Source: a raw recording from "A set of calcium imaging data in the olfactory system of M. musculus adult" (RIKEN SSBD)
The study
The authors use two-photon GCaMP imaging in living adult mice to record olfactory sensory neurons and mitral/tufted cells under controlled nasal airflow, varying airflow, odor and dilution.

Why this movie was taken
It is one trial of a concentration series, one recording of many. A tracheotomized mouse receives artificial sniffing (one cycle per 0.6 s, inferred) and 'Hex' (hexanoic acid or hexanal; name and 1:2700 dilution inferred from the file label). The olfactory bulb is filmed; the GCaMP3 signal (brighter when calcium rises) is inferred to come from mitral/tufted dendrites in glomeruli. Both panels show the same 509 x 24 µm strip. Top: fluorescence, gray. Bottom: dF/F against the mean of 48-53 s: black no change, red +30%, yellow +80%, white +150% or more (clipped), blue -25%, cyan -50%. It is blurred, without offset subtraction, motion or bleaching correction. Frames are 0.106 s apart, each the mean of 3 scans, an excerpt from 48.0 to 69.8 s of 73 s. Stimulus times are not recorded; onset near 55 s is inferred from other sampled trials. No structures are labelled.

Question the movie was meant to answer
Does fluorescence change around odor presentation at this dilution, and if so where, when and in which direction?

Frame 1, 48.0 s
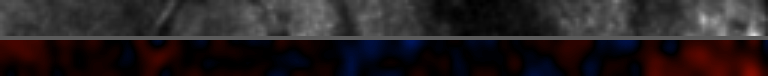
The strip is a thin slice through the surface of the olfactory bulb in a living mouse, where mitral and tufted cells probably spread their apical dendritic tufts inside glomeruli. In mice generally, each glomerulus collects axons from sensory neurons expressing one odorant receptor. Those axons release glutamate onto the tufts, and local interneurons shape or suppress the output. Calcium enters the dendrites during synaptic drive and spiking, and GCaMP3 reports it with a lag of some hundreds of milliseconds, so single 0.6 s sniffs may blur together. Mouse glomeruli are roughly 50-100 µm wide, so 509 µm should cross several. The experiment asks which of them dilute 'Hex' excites or suppresses while artificial sniffing keeps airflow steady.

The bulb is now in its pre-odor state. Patches of GCaMP3-bearing neuropil are separated by darker gaps, perhaps blood vessels or sparsely labelled tissue, and one thin oblique line could be a dendrite or a vessel edge. Resting fluorescence is highest at one end, which reflects expression and focus as well as calcium. That end sits modestly above its 48-53 s mean, while other patches lie slightly above or below theirs. This probably mixes spontaneous or airflow-driven activity with noise and small tissue movements, and one frame cannot separate them.

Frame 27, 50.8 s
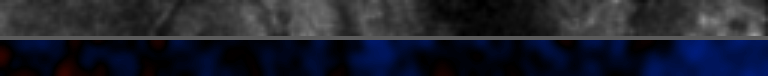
The bulb is still in its pre-odor state, and its baseline already beats in time with the inferred sniff. The resting-bright end peaks near 48.6, 49.2, 49.8 and 50.4 s, each time 5-9% above its mean, and falls 5-9% below it in between, as it is now. That is one cycle per 0.6 s. No patch shows a sustained response, so its elevation at 48.0 s was only one phase of this rhythm.

The swings are probably largely neural. The other neuropil rises and falls at the same period but slightly later: at 50.3 s the end patch is already up about 7% while most of the strip is still low, which argues against a uniform change in illumination. In mice generally, airflow alone drives sensory axons in about half of glomeruli and mitral-cell dendrites in more [PMC13116878], and this can entrain mitral/tufted cells to the sniff cycle. The neuropil and oblique line hold their places, so sideways drift is small, but slight focus shifts with each sniff could mimic calcium changes. A convincing odor response must outlast or exceed these swings.

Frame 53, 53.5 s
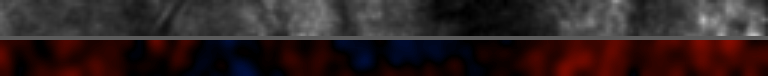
The bulb is still in its pre-odor state, and its baseline keeps pace with the inferred sniff. The resting-bright end rises near 51.1, 51.6, 52.2, 52.9 and 53.4-53.5 s and dips between, once every 0.6 s. The farther neuropil patches follow the same period about 0.1 s later, and the opposite end follows last, near 51.7, 52.3, 53.0 and 53.6 s. Amplitudes vary from sniff to sniff: most patches rise 8-10% at 51.7 s and only 3-6% at the next peak.

Airflow is probably driving sensory input to the tufts, with glomeruli differing in strength and phase. The steady lead of one end over the rest is hard to explain by a single rigid movement or a light change, although airflow-linked shifts in focus may add to it, particularly when most patches swing together. The current rise, about 8-10% at the end patch and its neighbour, is no larger than earlier ones and is not evidence of odor.

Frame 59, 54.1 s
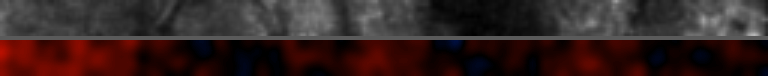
The bulb goes through one more complete cycle of its baseline rhythm in one inferred 0.6 s sniff, and the lag across the strip repeats. The brightest end patch is high at 53.5 s, low at 53.7-53.8 s and high again at 54.0 s. The dimmer neuropil at the opposite end trails by roughly 0.1 s: it is still raised at 53.6 s, low at 53.8-53.9 s and clearly up now, as the bright end fades.

Such a lag could mean that glomeruli receive airflow-driven input at different sniff phases, as known from mouse bulb, and it argues against a global light change. The fall within about 0.2 s does not rule out calcium: GCaMP3 measured outside tissue releases calcium with a half-time near 0.13 s at body temperature [PMC4630588]. Tissue moving through focus with each sniff could still contribute. The opposite end's current rise, about 13%, is its strongest so far, but a single peak on this rhythm is not yet an odor response.

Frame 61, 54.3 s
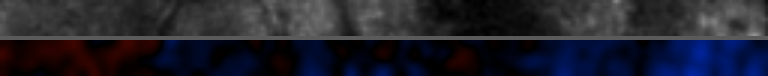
The bulb enters the falling half of another baseline cycle, and the lag between its two ends repeats. The brightest end patch, near its mean at 54.1 s, drops below it at 54.2 s and further to about 9% low at 54.3 s, about 0.6 s after its last low near 53.7 s. The middle neuropil sinks from slightly raised to at or slightly below its mean. The opposite end fades too, but is still weakly raised, so it again trails. Another low on schedule fits sniff coupling.

Airflow-driven input to the tufts is probably waning at different times in different glomeruli. Tissue shifting slightly in depth with each sniff may add to the drop, even though the neuropil keeps its place sideways. The opposite end's strong rise is fading, as expected of a cycle peak rather than a sustained odor response. The bright end's dip fits the rhythm and needs no odor-evoked inhibition.

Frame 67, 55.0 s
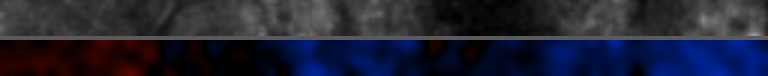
The bulb completes another cycle of its baseline rhythm and returns to almost the same spatial pattern, so it still shows no clear odor response at the inferred onset. The brightest end is low at 54.3 s, raised at 54.6-54.7 s, falling by 54.8 s and low again at 55.0 s, about one inferred sniff later. Its neighbouring neuropil peaks at 54.7-54.8 s and stays raised slightly longer.

The opposite end dips at 54.5 s, rises at 54.7-54.8 s, fades at 54.9 s and is up again at 55.0 s, when the bright end is lowest. The simple 0.1 s lag I proposed earlier does not explain this extra rise. Glomeruli may receive airflow-driven input with different time courses, but a sniff-linked tilt of the tissue could also brighten one end while dimming the other. The bright patch mid-strip stays mostly below its mean. Its dip is shallow and predates 55 s, so it is probably drift or focus rather than odor-evoked inhibition.

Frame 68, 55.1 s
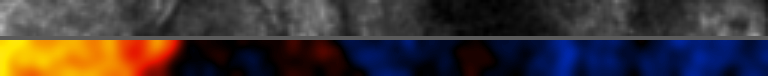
The neuropil at the end opposite the resting-bright patch abruptly switches on, the first change that clearly exceeds the baseline rhythm. Within about 0.1 s it climbs from slightly raised to roughly 65% above its mean over most of its extent and about 40% near the oblique line, and its raw GCaMP3 fluorescence brightens too. The active neuropil runs for about 120 µm from the edge of the strip and stops sharply near that line. It may continue outside the view, and mouse glomeruli have a median effective diameter near 78 µm [PMC12686850], so it is probably more than one glomerulus or an unusually large one. The middle barely changes and the resting-bright end stays below its mean, so neither a light change nor whole-tissue motion explains it well.

The timing fits the inferred odor onset. Odor-activated sensory neurons are probably releasing glutamate onto mitral/tufted tufts here, and such a steep rise suggests many dendrites admitting calcium nearly together. The extra rise at 55.0 s, which I attributed to input timing or tilt, was more likely the foot of this response. Whether it persists across sniffs is not yet shown, and the low resting-bright end still fits its rhythm rather than inhibition.

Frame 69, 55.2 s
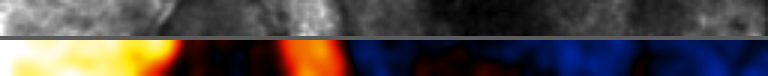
The odor response now recruits a second unit of the bulb, about 0.1 s after the first. A roughly 45 µm wide neuropil patch, barely above its mean at 55.1 s, jumps to about 50-70% above it, and its raw GCaMP3 fluorescence brightens within fixed edges, so calcium entry explains this better than tissue movement. Meanwhile, the first region climbs from about 50-80% to well past 100% in places, with its border unchanged.

About 65 µm of labelled neuropil between them stays near its mean. Activity is therefore not spreading continuously through the imaged tissue; more likely, separate glomeruli receive input from sensory neurons with different receptors. In mice generally, weaker receptor binding or slower input can delay a glomerulus, which could explain the later start here. The remaining neuropil is mostly slightly low. Its dip is no deeper than in the baseline rhythm, so inhibition is unproven; the bright end's failure to rebound over the next 0.1-0.2 s would support it.

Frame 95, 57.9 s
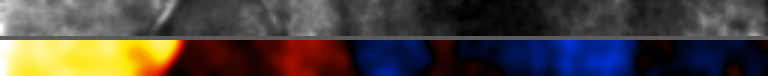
The odor now drives at least three parts of the bulb along different time courses, while other glomeruli are suppressed. The first region passes 150% by 55.3 s and stays strong, dipping once per inferred sniff at 56.1, 56.8, 57.3 and 57.9 s, with the later dips deeper. The narrower second unit peaks near 130% around 55.5 s, then steps down sniff by sniff to about 25% at 57.0 s and stays weakly raised. Its input probably wanes through receptor adaptation or local inhibition; odor ending alone would not readily spare its neighbour.

The resting-bright end first misses its usual upswing and sinks to about 15% below its mean by 55.5 s. From 56.4 s it turns around and peaks about 13-17% above it with each sniff, beyond its pre-odor peaks of 9% or less. A brief inhibition or loss of input overtaken by odor-driven excitation could produce this. The neuropil between the two main units also gains small sniff-timed rises.

Neuropil beside the second unit stays 5-9% low, almost without its sniff rhythm, and a patch farther along stays mostly 10-17% low with a weaker one. Losing the rhythm as well as the level favours odor-evoked suppression over drift or bleaching. It also suggests that their earlier swings were mainly neural, since tissue motion should have continued. Interneurons may inhibit these tufts; alternatively their sensory input falls, as glutamate imaging in mouse bulb often shows for suppressed tufts [PMC8059884].

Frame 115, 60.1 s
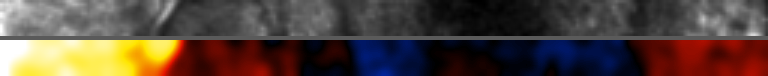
The strongly responding region stays active but is slowly weakening. Its trough at 59.7 s, roughly 75% above its mean, is lower than the 105% or so at 57.9 s. Its peak now, about 120%, is below that at 58.3 s, which was over 140%. Each pair lies about 1.8 s, or three inferred sniffs, apart, so the decline is not just a change of sniff phase. Sensory adaptation or presynaptic inhibition probably reduces glutamate release here, though a falling odor concentration would look similar.

The resting-bright end rises and falls almost exactly with this region, peaking 14-20% above its mean at 58.2, 58.8, 59.4 and 60.0 s. Before odor, the strong region trailed it by about 0.1 s, so odor has probably moved the strong region's input earlier in the sniff. The narrower second unit is back within about 15% of its mean, and its small rises at 58.5, 59.0 and 59.6 s come in the strong region's troughs. Two excited areas thus work in nearly opposite sniff phases, which one movement of the whole tissue would not readily produce.

The dimming beside the second unit persists at about 8-10%, with almost no rhythm; lateral inhibition or reduced sensory input could hold it there. The farther patch stays mostly 12-17% low but is only about 6% low now, shallower than at the same phase at 58.3 s; this may be early recovery, but one sample cannot settle it.

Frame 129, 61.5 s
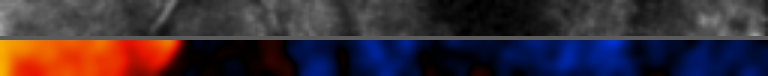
The strongly responding region keeps weakening while still following the sniff. It peaks near 60.1, 60.6 and 61.2 s at about 120, 113 and 91% above its mean, with lows of about 73% at 60.4 s and 62% at 61.0 s. By 61.5 s it has reached about 43%, well below the low of three inferred sniffs earlier, so the decline continues and may be quickening. Glutamate release onto these tufts is probably falling through adaptation, presynaptic inhibition or dwindling odor; with stimulus times unknown, odor offset is possible.

The resting-bright end stays in step with it, reaching about 20% at 60.0 and 60.6 s, about 14% at 61.1 s, and then dropping about 6% below its mean now. Its odor-period excitation is therefore fading at the same time, as a shared loss of odor-driven input would predict.

The narrower second unit now dips about 7% below its mean, perhaps mild suppression after its transient. The neuropil beside it stays 6-11% low and the farther patch 7-14% low through high and low phases alike, which weakens my hint of early recovery.

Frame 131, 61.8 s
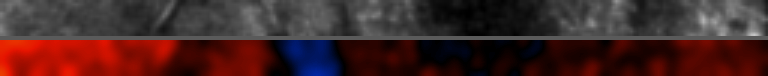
The bulb's response pattern is breaking up: the strongly responding region loses drive while most other neuropil rises. The strong region falls steadily from about 43% to 25% above its mean, so the low at 61.5 s was not an ordinary sniff trough. Over half a second after its last peak it has not rebounded, so glutamate release onto these tufts is probably waning further, possibly because odor is ending.

Elsewhere, the neuropil between the two responding units, the dimmed tissue beside the second unit, the farther low patch and the resting-bright end all climb to about 5-12% above their means, mostly in the last 0.1 s. In the two suppressed patches this is the first clear sniff-timed upswing after a long flat or weakened stretch, so loss of odor-driven suppression, perhaps with rebound firing, could explain it. However, so abrupt and shared a rise, including tissue that was not dimmed, also fits ordinary airflow-driven input or a focus shift. Persistence across sniffs would favour release from suppression.

The second unit stays about 10% low within sharp edges, which argues against a global light change and favours local suppression after its transient excitation.

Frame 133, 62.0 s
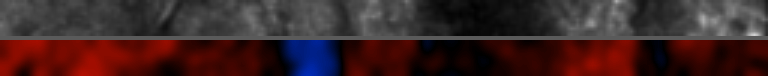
The bulb is shutting down its main odor response. The strongly responding region falls from about 25% to roughly 16% above its mean, about 0.7 s after its last peak, so a full inferred sniff has passed without a rebound. A smooth fall to less than half its 61.5 s level in about 0.5 s fits calcium clearance and GCaMP3 decay after glutamate input stops, making odor offset more likely than adaptation alone.

The shared rise elsewhere now separates. The resting-bright end and the neuropil beside the second unit peak at 61.9 s and then ease, as in an airflow-coupled swing. The farther patch, the one held low during odor, keeps climbing to about 14% above its mean, stopping at a sharp border. A focus shift explains this poorly; release from suppression with rebound firing is plausible, though 0.2 s cannot show persistence.

The second unit deepens to about 13% low, so its probable suppression outlasts its neighbours' recovery.

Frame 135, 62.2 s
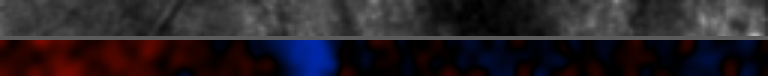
The bulb's shared rise ends after less than one inferred sniff, while the main odor response keeps decaying. The farther patch drops from about 14% above its mean to near it within 0.2 s, and the resting-bright end slips slightly below its own. That rise and fall was therefore probably mostly an airflow-coupled swing, perhaps with some depth motion, which weakens the rebound firing I suggested at 62.0 s. Even so, the farther patch settles near its mean rather than 12-17% below, so release from odor-evoked suppression remains possible.

The strongly responding region fades to about 7% above its mean, with no rebound about 1 s after its last peak. Odor-driven glutamate release has probably stopped, leaving calcium clearance and indicator decay.

The second unit stays about 15% low, and its dimming spreads slightly toward the strong region. It does not follow the shared swing, so lingering local inhibition, reduced sensory input or an afterhyperpolarization of its own tufts is more likely than motion.

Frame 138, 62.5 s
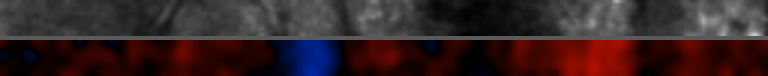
The farther patch, held low during the odor, now takes part strongly in the post-odor rhythm. From near its mean at 62.2 s it climbs to about 16-17% above it by 62.4-62.5 s, roughly one inferred sniff after its 62.0 s rise and slightly higher; its pre-odor peaks reached 11% at most. The rise fills about 50 µm and stops at the same sharp border, consistent with a single glomerulus. Its return means I discounted rebound too readily at 62.2 s: airflow-driven input probably sets the timing, while release from suppression may let these tufts respond more strongly. Two cycles are thin evidence, and depth motion may contribute.

The resting-bright end rises more weakly, peaks near 10% at 62.4 s and is already easing, so the two do not simply move together. Neuropil beside the second unit gains about 7%.

The strongly responding region is close to its mean, its calcium nearly cleared. The second unit stays about 12-16% low through the whole swing, supporting persistent local suppression.

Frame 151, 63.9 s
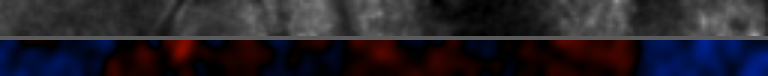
The second unit is coming out of its long suppression. Its tufts stay about 8-16% below their mean through 63.5 s, hardly following the neighbours' swings, then rise to about 6% above it by 63.8 s as their raw GCaMP3 fluorescence brightens. This coincides with a sniff-timed rise in surrounding neuropil, and at 63.9 s the second unit has eased only to near its mean. Airflow-driven input has probably re-engaged these tufts as local inhibition or an afterhyperpolarization wore off; so steep a return suits renewed calcium entry better than gradual drift. A single cycle cannot show lasting recovery.

The farther patch peaks near 63.1 and 63.7 s, each time about 18% above its mean, supporting strengthened sniff coupling after odor. The resting-bright end is near its mean and falling at these peaks, so whole-tissue motion is not the sole cause.

The strongly responding region settles unevenly as its response ends: its outer part lies about 4% low, while the part toward the oblique line stays slightly above its mean. This favours two neighbouring glomeruli, though drift or bleaching is possible. Just beyond the dark gap beside that line, a second, parallel thin process brightens over about 1 s from 62.4 s, while the first line keeps its place. Calcium may be rising slowly in a thin neurite, or a structure may have come into focus.

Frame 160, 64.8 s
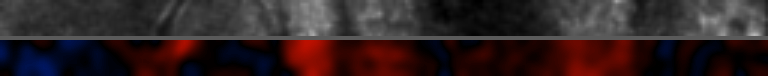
The second unit has recovered from its long suppression and now joins the post-odor sniff rhythm. Its tufts dip only slightly below their mean at 64.1 s, reach about 13% above it at 64.3-64.4 s, ease by 64.5-64.6 s, then climb to about 16% now. Its raw GCaMP3 fluorescence brightens within fixed edges. The rises lie about one inferred sniff apart, so airflow-driven input is probably reaching these tufts again. The larger second rise suggests rebound excitability or waning inhibition, though two cycles prove no trend.

The farther patch rises with it, to about 11% above its mean, less than in its first cycles after odor. The resting-bright end is low at 63.9 and 64.5 s but recovers by 64.1 s, before the second unit. Different input phases could explain this lead, which was also present before odor, although depth motion may still contribute.

The outer strong region remains about 3-5% low. The thin process beyond the oblique line stays bright through high and low sniff phases. The first line has not moved, so a sideways shift of the edge does not explain it; slow calcium in a neurite or a change of focus could.

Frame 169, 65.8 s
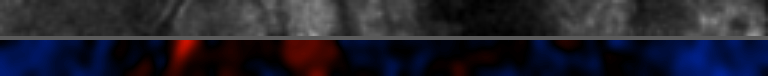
The second unit responds more strongly with successive sniffs after its long suppression. Its tufts peak near 23% above their mean at 64.9 s and 28% at 65.6 s, about one inferred sniff apart. With the 13% peak at 64.3-64.4 s, that makes three growing cycles, supporting the trend I left open. The farther patch reaches only about 11-13% in both of the latest cycles, so the growth is local. These tufts are probably rebounding in excitability or shedding inhibition while airflow-driven input sets the timing.

Depth motion may still shape the rhythm. At 65.1 s and now, most neuropil drops together and raw detail in the resting-bright end softens. The second unit's fall to about 8% within 0.2 s is steep, but not beyond what GCaMP3 can follow, so it cannot by itself prove motion. The resting-bright end is already falling while the second unit peaks, so its earlier phase persists.

The outer strong region remains about 3-6% low, with no renewed odor response.

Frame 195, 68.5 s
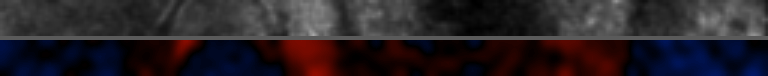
The second unit's post-odor rebound has stopped growing and partly subsided. Its tufts, which peaked near 28% above their mean at 65.6 s, reach only about 16% at the very next sniff, 66.1 s. They then peak near 12% at 66.7 s, 17% at 67.4 and 67.9 s, and 12% now, falling close to their mean between. The growing trend I described at 65.8 s was therefore short-lived; excitability is probably settling while each sniff still drives these tufts.

The neuropil beside it keeps swinging to about 7-10% with each sniff, at 66.1, 66.7, 67.3 and 67.9 s, but only weakly at 68.5 s. The farther patch's peaks shrink from about 8% to 3-6%, well below the 18% of its first cycles after odor, so its rebound is subsiding too. The resting-bright end rises at 67.2 s while the farther patch is still low, favouring different input phases, whereas the broad drop at 67.6 s still allows depth motion.

The outer strong region remains about 2-7% low, with no renewed odor response.

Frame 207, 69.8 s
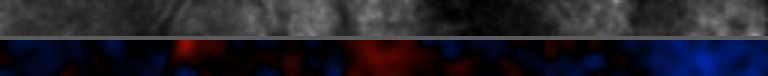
The second unit's post-odor rebound is probably subsiding. Its tufts, about 12-14% above their mean at 68.5 and 69.1 s, are slightly below it at 69.6 s and only at it now, when the next rise was due. Shifted sampling explains this poorly, because the resting-bright end keeps its phase, near its mean at 69.0 and 69.6 s and low at 69.2 and now. The neighbouring neuropil still rises about 8-12%, so airflow-driven input probably continues while this unit's own excitability settles, although one missed cycle is not proof.

The farther patch's swing stays small, about 8% at 69.1 s and 3% at 69.7 s. Most neuropil dips together at 68.7 and 69.4 s, so depth motion may still contribute.

The outer strong region shows only a brief, weak rise at 69.1-69.2 s and no renewed odor response. The thin process beyond the oblique line stays bright through every phase with the first line in place. Lasting calcium entry into a neurite and a lasting focus change both remain possible.

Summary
In mouse olfactory bulb, each glomerulus pools sensory axons carrying one receptor type. These axons excite mitral/tufted dendrites, while interneurons restrain them. Here GCaMP3 probably reports calcium in those dendrites. From 48 to 55 s the neuropil beat at the inferred 0.6 s sniff period, the resting-bright end leading the rest by about 0.1 s, probably through airflow-driven input with some depth motion.

At 55.0-55.1 s a region at least 120 µm wide, at the end opposite the resting-bright patch, switched on. A separate unit about 45 µm wide followed at 55.2 s. The region exceeded 150% above its mean by 55.3 s, followed the sniffs while weakening, and fell close to its mean by 62.5 s without a rebound after about 61.2 s. The narrow unit peaked near 130%, was close to its mean by about 59 s, and then sat about 8-16% low at 61.7-63.5 s. The resting-bright end dipped first, then rose 13-21% with most sniffs from 56.4 to 61.2 s. Neighbouring neuropil and a farther patch dimmed and lost much of their sniff rhythm during the response. From 61.8 s these patches, and from 64.3 s the narrow unit, swung above their means with the sniffs; the farther patch and narrow unit swung less by 69.8 s.

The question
Partly answered. Fluorescence clearly changes near the inferred odor onset, mainly upward and in particular places. The wide region rises at 55.0-55.1 s and the narrow unit at 55.2 s, both far beyond the 48-55 s swings, while tissue between them at first stays near its mean. The resting-bright end shows a weaker, sniff-timed increase. The main response starts to end at about 61.2 s and is gone by 62.5 s; in the 1:300 trial of the same strip the last peak falls at the same time, so odor offset is the likely cause.

Decreases are smaller. The neuropil beside the narrow unit stays about 8% low and the farther patch about 13% low during the response, and the narrow unit is low afterwards. Drift, focus and bleaching are uncorrected, but recovery within one frame or two after 61.7 s, the damped sniff rhythm and a similar dimming at 1:300 all favour real suppression.

Stimulus times are unrecorded, no odor-free trial was compared, and one trial per dilution cannot establish reliability or concentration dependence.

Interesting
1. The narrow unit went from brief excitation to suppression, then to growing sniff-timed peaks, reaching 28% at 65.6 s and only 12-17% from 66.1 s on. Local inhibition followed by rebound excitability could explain this, or changing sensory input. I am fairly confident of the sequence, which recurs in outline at 1:300, less so of the mechanism. Repeat trials with a GABA receptor blocker, and imaging of the sensory axons feeding this unit, would separate the two.

2. Suppressed neuropil lost its sniff rhythm during odor, from about 5% to 1% in amplitude beside the narrow unit, and regained it at offset; the farther patch then peaked at 18%, above its pre-odor 11%. Motion alone should have continued, so this rhythm is probably mainly neural. Lateral inhibition could silence it, but glutamate imaging in mouse bulb finds that suppressed mitral/tufted signals usually accompany reduced glutamate input [PMC8059884]. Confidence is moderate. A calcium-insensitive reference dye, glutamate imaging and paused-airflow trials would test it.

3. During odor the wide region peaked about 0.1 s earlier in the sniff than before, in step with the resting-bright end, while the narrow unit's small rises fell in its troughs. The two excited units also differed greatly in duration. Receptor affinity, local inhibition or input timing could set these differences. I am confident of the durations and fairly confident of the phases, but the onset gap is only one frame. Faster imaging across concentrations, with sensory axons recorded alongside, would show whether they arise in the nose or the bulb.

